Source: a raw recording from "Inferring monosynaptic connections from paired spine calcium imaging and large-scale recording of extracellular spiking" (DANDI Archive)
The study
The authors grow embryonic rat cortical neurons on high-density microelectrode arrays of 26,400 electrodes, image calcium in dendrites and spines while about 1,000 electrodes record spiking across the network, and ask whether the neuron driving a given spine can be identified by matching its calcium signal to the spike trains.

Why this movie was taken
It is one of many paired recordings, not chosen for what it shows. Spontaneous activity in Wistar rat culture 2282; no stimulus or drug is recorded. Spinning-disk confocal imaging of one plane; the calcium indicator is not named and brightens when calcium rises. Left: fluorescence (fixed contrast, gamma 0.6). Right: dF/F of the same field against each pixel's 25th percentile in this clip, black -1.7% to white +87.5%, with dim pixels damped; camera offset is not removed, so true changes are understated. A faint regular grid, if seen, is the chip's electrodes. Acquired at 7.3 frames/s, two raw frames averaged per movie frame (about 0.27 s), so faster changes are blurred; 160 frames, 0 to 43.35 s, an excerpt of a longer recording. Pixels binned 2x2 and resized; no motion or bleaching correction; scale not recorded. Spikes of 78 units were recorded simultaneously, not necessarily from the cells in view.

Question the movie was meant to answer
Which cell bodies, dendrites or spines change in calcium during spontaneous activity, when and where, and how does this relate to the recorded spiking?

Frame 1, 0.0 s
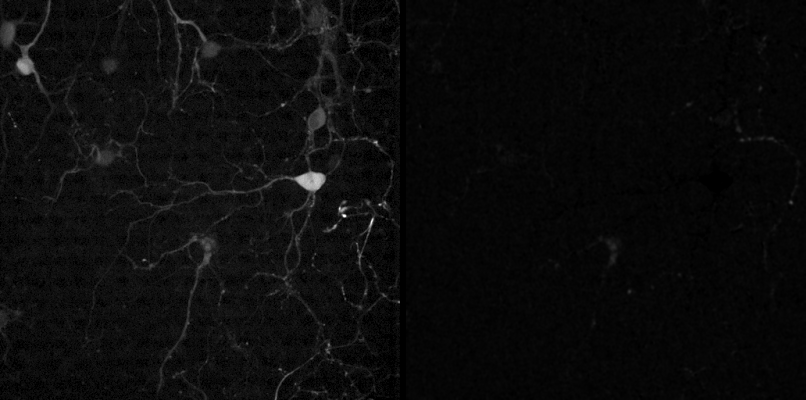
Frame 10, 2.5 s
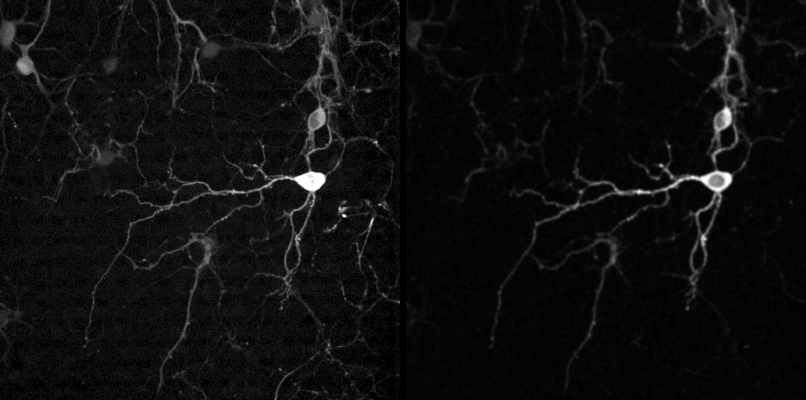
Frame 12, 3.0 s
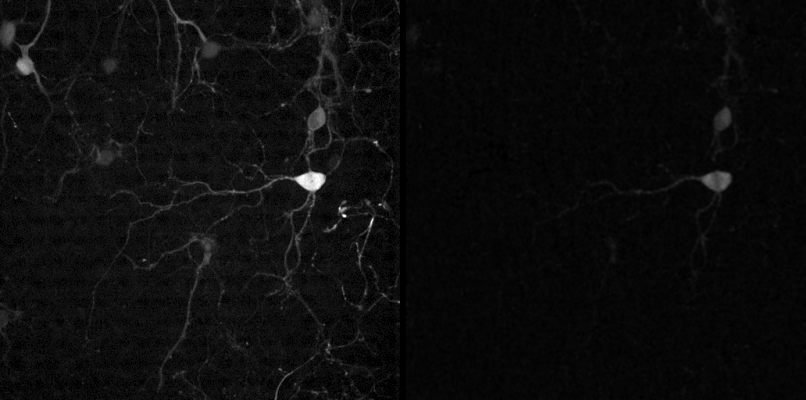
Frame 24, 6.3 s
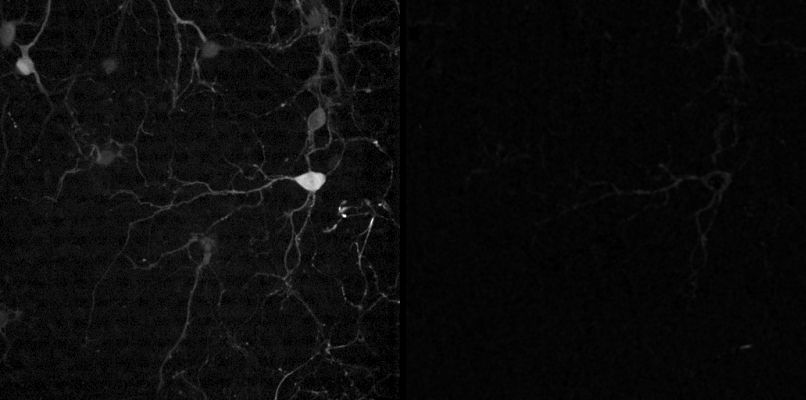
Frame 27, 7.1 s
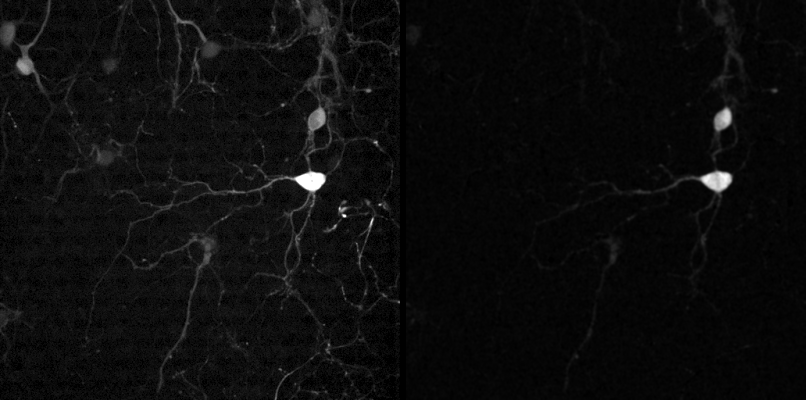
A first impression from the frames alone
A beaded, axon-like process is active shortly before several volleys, while the brightest cell is silent. The process is raised at 0.0 s (volley at 0.3 s), at 2.2 s according to the notes (burst at 2.5 s), and at 18.0 and 18.5 s (burst from about 18.8 s). A very faint trace in the same place may be present at 12.3 s, before the 12.5 s rise. The notes used it only to argue for another parent cell and looked at the mid-left cell as a possible leader. An axon that fires early in the build-up, especially after pauses, would be a better candidate for an early-firing unit. This is correlation only; it also rises within bursts (4.1 s), and its signal is weak.

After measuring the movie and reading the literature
A nerve fibre not shown to lead bursts
One thin beaded nerve fibre lit up before 8 of 17 large network bursts, no more than the 8.2 expected by chance, so in this 43-second clip it is not shown to be an early-firing leader.

The first reader saw a thin beaded process light up before several volleys while the brightest neuron was silent, and proposed an early-firing axon. Two decisive tests could not be run: unaveraged frames and a sorted unit's electrical footprint were not provided.

The process is real. In frames 1, 8, 9, 66 and 69 a curved fibre ending in a bright bead is raised along its length while the bright soma is at baseline. Bead and shaft follow each other (r=0.79) and the image does not drift.

Rises 'within bursts' have another source. A dendrite of the bright cell crosses the fibre's horizontal stretch. At that cell's 24 onsets the overlapped stretches rise, while the unobstructed shaft and bead do not.

The lead is not supported. Network peaks come every one to two seconds, so most events are soon followed by one. An upstroke came within a second before 8 of 17 large bursts, against 8.2 expected from shifted timing; stricter cuts gave 6 against 5.2 and 3 against 2.3. The aligned average has no pre-burst rise (family-wise p=0.985), although the same test finds the soma and another process. The event at 27.3 s stands between two bursts. The 0.0 s example overlaps its array peak and its onset is unseen; the 12.3 s trace is a decay. Those at 1.9-2.2 and 17.7-18.5 s do precede bursts, but were selected.

Some results go against this reading. Power is low: even a lead before every burst would be detected in only 47-73% of simulations. Over all peaks the burst frame is slightly raised (uncorrected p=0.052). The fibre may not be independent: the bead is lower after than before 12 of 17 large bursts (p=0.02). That dip depends much on the first part of the clip (p=0.11 after 20 s) and is not significant in the shaft.

Processing: two-frame averaging hides any lead of tens of milliseconds. The short excerpt can make a few coincidences look like a pattern, and probably did. Single-plane imaging cannot separate overlapping fibres, which produced the apparent within-burst rises. The percentile baseline is not the cause: linearised left-panel fluorescence gives the same trace.

In three other movies 0 of 351 picked spots led bursts; in this one 2 of 66 did, both probably background. The record does not mention the fibre; the paper could not be opened. The nearest opened work, PMC4673430, reports burst-predicting channels on arrays at 50 ms. The best reading is an ordinary axon of an unidentified cell, not visibly tied to volley onset. That it is an axon is inferred from its shape.

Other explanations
1. Early-firing 'leader' axon: about 10%. For: frames 8 and 66-69 do precede bursts. Against: 8 of 17 vs 8.2 by chance at any cut tried; level not related to the preceding pause (Spearman 0.07, p=0.79) or burst size (-0.33, p=0.22). Low power keeps it alive; a lead of tens of ms is below the 0.27 s frame.
2. Axon quieter after bursts (inhibited or depressed): about 15%. For: bead dip after bursts over the whole clip (0 of 153 shifts as low) and 12 of 17 bursts. Against: the dip weakens without the first 3 s (p=0.033), is not significant after 20 s (p=0.11), and the shaft does not confirm it (p=0.072, 0.27, 0.49); deconvolved bead p=0.31 and 0.08.
3. Branch of the brightest cell: about 2% for the beaded part; true only of the overlapping dendrite.
4. Motion, focus or display artefact: about 3%.

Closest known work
Nearest opened: PMC4673430 (passages). Cortical-culture channels consistently fire within 50 ms before network bursts; same kind of culture and the same idea, but electrical, selected by a burst-prediction score, and at a time scale this movie cannot reach. PMC3704672 (opened in full): burst leaders drive spontaneous and evoked patterns; electrodes, not imaged axons. PMC5567348 (passages): major leaders are 76 of 653 active channels. PMC11555060 (passages): HD-MEA in rat cortical culture, burst-dependent change in responses to optical stimuli; related only to a possible post-burst effect. PMC1857824 (not opened; abstract opening): single neurons with regular, periodic or bursting intervals. Left as new: nothing established; only that one imaged fibre is not visibly locked to volley onsets.

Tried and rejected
Drift (none: local crops and bead centroid, as the whole-frame estimate is dominated by the fixed grid). Bead with and without ring, left and right panels (r=0.98): same result. Upstroke cuts of 10, 15 and 20 units; burst cuts of 0, 190 and 270 spikes; activity fractions; lagged correlation with the deconvolved soma (-0.12 to 0.02): no lead. Level against pause and burst size: null. Post-burst dip: present in the bead over the whole clip, fails in the shaft and after 20 s. Not run, data not provided: unit footprints, unaveraged frames, the full 1,800-frame recording.

